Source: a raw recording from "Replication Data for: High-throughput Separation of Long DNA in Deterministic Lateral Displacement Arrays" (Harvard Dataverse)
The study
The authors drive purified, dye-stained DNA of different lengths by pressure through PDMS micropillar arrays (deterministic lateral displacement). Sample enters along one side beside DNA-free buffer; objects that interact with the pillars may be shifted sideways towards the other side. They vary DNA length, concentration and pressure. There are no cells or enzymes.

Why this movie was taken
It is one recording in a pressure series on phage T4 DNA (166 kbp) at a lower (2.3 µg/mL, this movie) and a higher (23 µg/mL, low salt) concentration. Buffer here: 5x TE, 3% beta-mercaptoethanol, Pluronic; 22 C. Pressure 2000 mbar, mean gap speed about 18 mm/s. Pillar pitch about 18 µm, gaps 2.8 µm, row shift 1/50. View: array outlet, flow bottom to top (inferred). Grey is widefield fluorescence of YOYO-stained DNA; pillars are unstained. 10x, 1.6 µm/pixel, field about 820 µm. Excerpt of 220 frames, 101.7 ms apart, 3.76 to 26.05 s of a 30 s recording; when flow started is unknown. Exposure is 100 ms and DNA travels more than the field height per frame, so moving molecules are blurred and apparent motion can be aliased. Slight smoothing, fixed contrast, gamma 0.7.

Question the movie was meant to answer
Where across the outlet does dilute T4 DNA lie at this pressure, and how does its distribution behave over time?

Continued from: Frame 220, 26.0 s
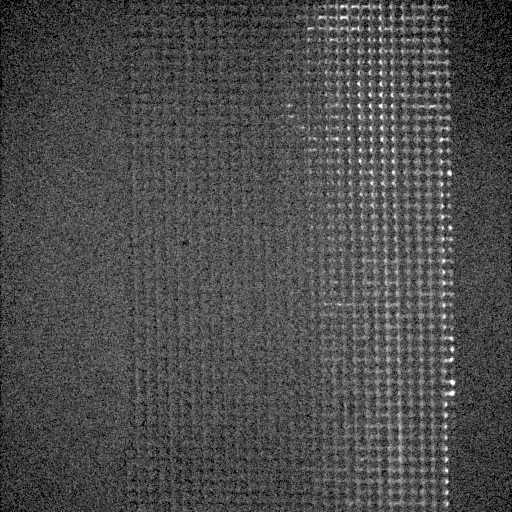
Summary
YOYO-stained T4 DNA, probably stretched by shear as well as coiled, flows between pillars with gaps comparable to its resting coil. The lattice pattern sums many molecules, brightest in the wider spaces where flow slows. From 3.8 to 26.0 s the stream occupies roughly the outer third of the array against one wall. Its inner border flickers by about one pillar column, and its faint shoulder by two or three, with almost no memory from one 0.1 s exposure to the next and no lasting shift. DNA arrives unevenly: pulses run along the wall lane at about 4 mm/s, more slowly than inside the stream.

A few objects travel outside the stream (4.4–4.5, 11.9, 16.3–16.4, 22.1 s). Each keeps to one lane, which leans away from the DNA-rich wall, at speeds of at least 6–8 mm/s where measurable. Some DNA is held up. A wall deposit persists for 22 s without net growth and flares as pulses pass. Near the outlet, strays and sideways bars recur at a limited set of sites. The last rows switch their pattern lastingly at 8.9–9.2 s, and DNA rings one pillar from about 20.9 to 23.7 s.

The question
The movie answers this partly. Dilute T4 lies in a band of 11 to 12 of about 30 lanes beside one wall, with a faint shoulder a few lanes further. Upstream and in mid-field its border shows no trend over 22 s; the only lasting change is in the last few rows before the outlet.

Bumping would carry DNA away from the wall it occupies, so most of it was probably little displaced, whereas the few streaking objects probably were bumped. In recordings of ten times more concentrated T4 in low salt, DNA lies toward the opposite wall at 20 mbar and near mid-array at 1000–2000 mbar. Salt and concentration differ there, so these are not strict controls, and the inlet is not seen here. Fluctuation faster than 0.1 s cannot be resolved.

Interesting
1. DNA is retained at the same wall pillars throughout, with a quickly changing load but a steady mean. This could mean adsorption, entanglement or a defect that may seed clogging. Retention is fairly certain; exchange of the core is not shown, since passing DNA alone could cause the flares. Bleach the deposit or switch to buffer, and measure recovery or loss.

2. Strays and bars recur at the same outlet sites, and one pillar was ringed by DNA for almost 3 s before it cleared. Snagging therefore happens, but most sites change within 0.1 s, as slow pockets or vortices would; in concentrated DNA, vortices between pillars collect and shed molecules [PMC10893274]. The switch at 8.9–9.2 s suggests local flow can be rerouted, perhaps by lodged material. Image pillars at high magnification and send beads through the same rows.

3. One short upstream lane segment, 80–95 µm long, stays bright in every exposure. It is longer than one dye-saturated T4 molecule (about 76 µm), so overlapping tethered molecules, stuck material or an optical effect are possible; my confidence is low. Stop the flow and watch for recoil, using short strobed exposures.

